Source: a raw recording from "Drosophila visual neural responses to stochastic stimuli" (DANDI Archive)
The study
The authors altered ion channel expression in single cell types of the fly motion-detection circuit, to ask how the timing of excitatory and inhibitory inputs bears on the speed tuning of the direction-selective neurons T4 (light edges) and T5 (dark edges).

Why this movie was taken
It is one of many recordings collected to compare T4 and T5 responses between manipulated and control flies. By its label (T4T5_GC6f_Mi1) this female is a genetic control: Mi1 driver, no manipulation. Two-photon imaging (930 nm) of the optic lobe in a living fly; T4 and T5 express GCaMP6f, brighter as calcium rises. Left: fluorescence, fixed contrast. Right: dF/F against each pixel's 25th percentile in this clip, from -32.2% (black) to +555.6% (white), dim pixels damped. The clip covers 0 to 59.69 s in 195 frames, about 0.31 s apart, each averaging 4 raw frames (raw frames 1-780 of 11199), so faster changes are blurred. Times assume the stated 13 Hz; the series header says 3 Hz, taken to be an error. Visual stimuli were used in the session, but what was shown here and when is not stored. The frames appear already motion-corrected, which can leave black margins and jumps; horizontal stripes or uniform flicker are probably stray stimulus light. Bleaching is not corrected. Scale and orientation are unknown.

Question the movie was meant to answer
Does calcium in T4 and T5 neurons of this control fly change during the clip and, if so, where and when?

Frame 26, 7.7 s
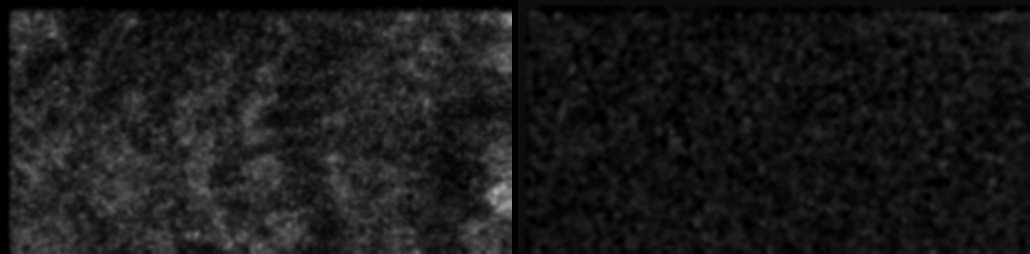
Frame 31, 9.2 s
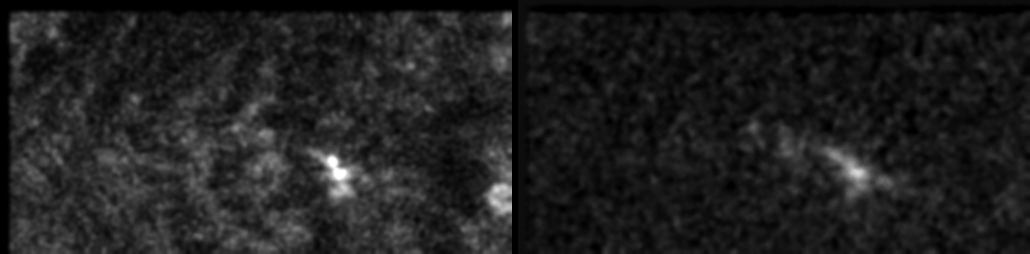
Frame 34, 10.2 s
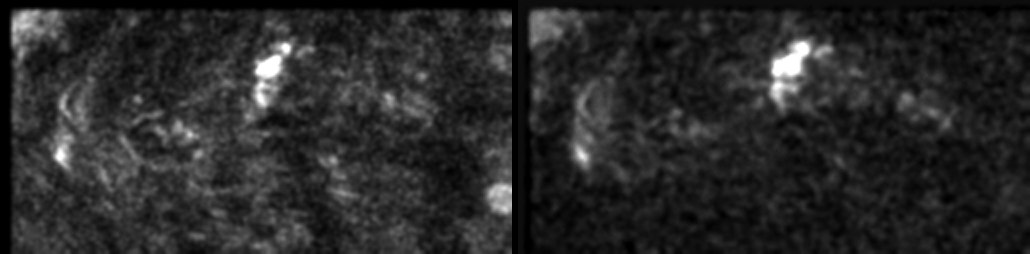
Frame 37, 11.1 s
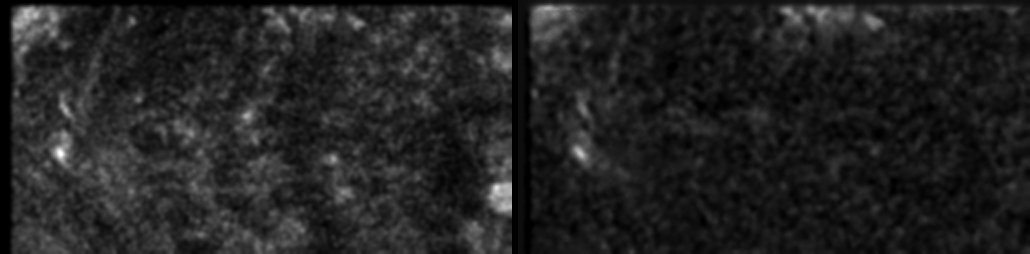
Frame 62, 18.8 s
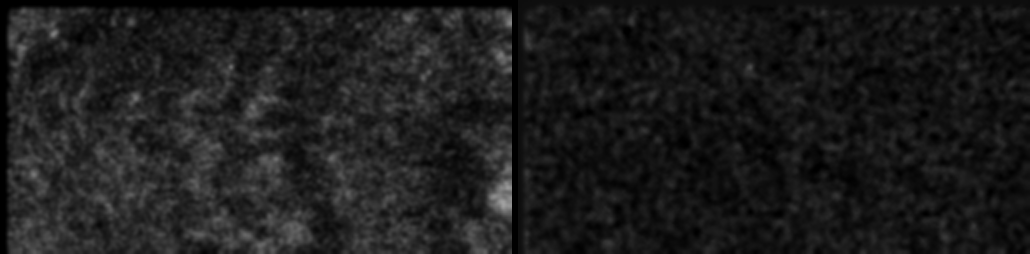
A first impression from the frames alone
Stationary calcium rise of about four seconds in two separate places just after a fast sweep. Frames: the row clears after the sweep, refills from 11.7 s, peaks near 13.5 to 14.2 s and is lost by about 16.3 s, with little movement. A weak patch at the start of the first sweep rises with it. Most other groups clear within about a second, and no other burst in the clip has a second phase of this size. Known: calcium clearance alone would give a decay, not a renewed rise after baseline. Inference: the two places may look at one point in visual space where an edge slowed, stopped or flickered. A second contrast type, spontaneous activity or a slow network rebound are alternatives.

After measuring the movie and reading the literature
Local calcium glow once after an edge sweep
In one control fly, about two seconds after a fast moving edge had passed, two neighbouring spots in the motion-sensing area lit up together again for about four seconds; this followed one of four fully recorded edges there, smaller local glows followed an edge in some other flies, and the cause is untested.

What cannot be settled comes first. No stimulus times, receptive-field maps or behaviour records exist here, and the clip ends six frames after the repeated light edge peaks, before a second late rise would be due. The cause is untested.

The movie shows bands that look like the four lobula plate layers (inferred). Comparing six flies gives an outline of the display: sweeps recur near frames 30-42, 70-80, 108-120, 150-160 and 187 onward, with stray light up after the first and third and down after the second and fourth. Light and dark edges therefore probably alternate, with a steady screen between (inference).

The reported event is real. A bead row crossed by the first light edge falls from dF/F 1.83 to 0.21, then climbs to 1.91 at 14.2 s and fades by about 17 s. At half height it lasts 9 frames, against 2-3 for each of five sweeps. A weaker site in the third layer follows it, even after slow trends are removed (r 0.62, beyond all 16 time shifts; control -0.18). The gap between layers does so too (0.51), so some light or fibre signal is shared, and the two sites were not positively linked in quiet frames. The glow drifts slightly and returns, far slower than the 60-68 px/s sweeps.

Sweep order supports closeness: the right-hand site leads in three of three sweeps one way and lags in two of two the other way. They probably view neighbouring points, not exactly one point. Nothing shows that an edge stopped or flickered there.

In this fly the late rise followed one of four fully recorded sweeps, one of two by light edges. Across six flies, 3 of 12 fully recorded light-edge passages were followed by a local rise in two or more places; the two in other flies were smaller and came at other lags. None of ten passages in other flies showed a full-size event, although a planted copy was found in all ten. This weakens any claim of uniqueness and keeps an irregular after-effect possible. Spots of equal or longer duration but lower amplitude also exist, one in this movie.

Averaging four raw frames hides flicker faster than about 1.6 Hz and may smooth fast bursts into a glow, but cannot make a rise 15 frames long. The dF/F baseline is not responsible, as raw fluorescence shows the rise. If the true rate were 3 Hz, all durations would be about four times longer. The 60 s excerpt, 780 of 11199 frames, prevents the repeat test. Image shift, stray light and saturation fail to explain the event.

My best guess is local visual drive, about 45%, with spontaneous activity, after-effect and a different stimulus open. Nearest opened paper: PMC10103069. The source paper could not be read.

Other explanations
(1) Spontaneous or internally generated activity shared by inputs, about 20%. For: off-sweep local rises in other flies, at variable times; no repeat. Against: the two sites share close sweep timing.
(2) Irregular after-effect or rebound of the light edge, about 15% (raised). For: 3 of 12 fully recorded light-edge passages in six flies are followed by a local rise in two or more places (main 1, 15983222 1, 15982536 1), plus a single spot after a fourth; all in the lit phase. Against: lag varies; in this fly no re-rise after the opposite light edge (at most 0.15 against 1.69) or within 6 frames of the repeat (0.04), where the clip stops too early for a fair test. Local rises also occur in dark phases (15983189 f87-96 and f165-174; main left-edge spot f160-171).
(3) Separate stimulus in this fly, about 15%. For: 11199 raw frames against 12762 in the other five. Against: the edge clock matches in the first 60 s. Not testable.
(4) Motion, focus, stray light, bleaching or saturation, below 3%.
(5) Indicator decay alone: excluded by the renewed rise.

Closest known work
Nearest opened: PMC10103069. Spontaneous retinal movements excite HS/VS cells of the lobula plate with a stationary grating; responses are weaker in a uniformly lit arena. Same: lobula plate activity with a static scene. Differs: wide-field cells, electrophysiology, brief responses. The weaker response in a uniform field speaks against my leading account unless a border was in view.
PMC5582866 (opened): flicker at single columns drives T4/T5. Same: stationary local stimulus, local calcium. Differs: controlled stimulus, no delayed event.
PMC13211874 (opened, a check, passages): Mi1 holds a plateau in maintained light. Differs: onset-locked, not a delayed local rise.
PMC8891015 (opened, a check, passages): T4 voltage for moving edges; no delayed rise in what I read.
PMC5047565 (opened, a check, no keyword match; abstract only): layer-specific responses to moving stimuli.
Left as new: only one delayed, four-second, two-layer local rise in T4/T5 terminals, cause unknown; not a new mechanism.

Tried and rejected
Rejected as causes: frame shift, stray-light step, saturation, bleaching. My first other-fly search used one fixed window, f39-56, although sweeps end later in some flies, and missed the event in 15983222; a check replaced it with windows aligned to each fly's light edge and a planted positive control. Not counted: 15983335 re-rise score 146 at x482, a slow increase near the image margin with no local event in the frames; 15982536 first light edge, score 100 but only 8 grid points, by the tissue margin. Simple run detection failed with strong stray light.
My claim that none is as long is withdrawn: a left-edge spot in this same movie also has FWHM 9 frames (peak 192%, f165), and a spot in 15983222 lasts 15 frames (125%, possibly not T4/T5 terminals). The main event is larger in amplitude than both (382%).
My statement that 15983189's rises recur about every 80 frames is softened: peaks f4, 92, 171, spacings 88 and 79; stimulus locking is unproven.

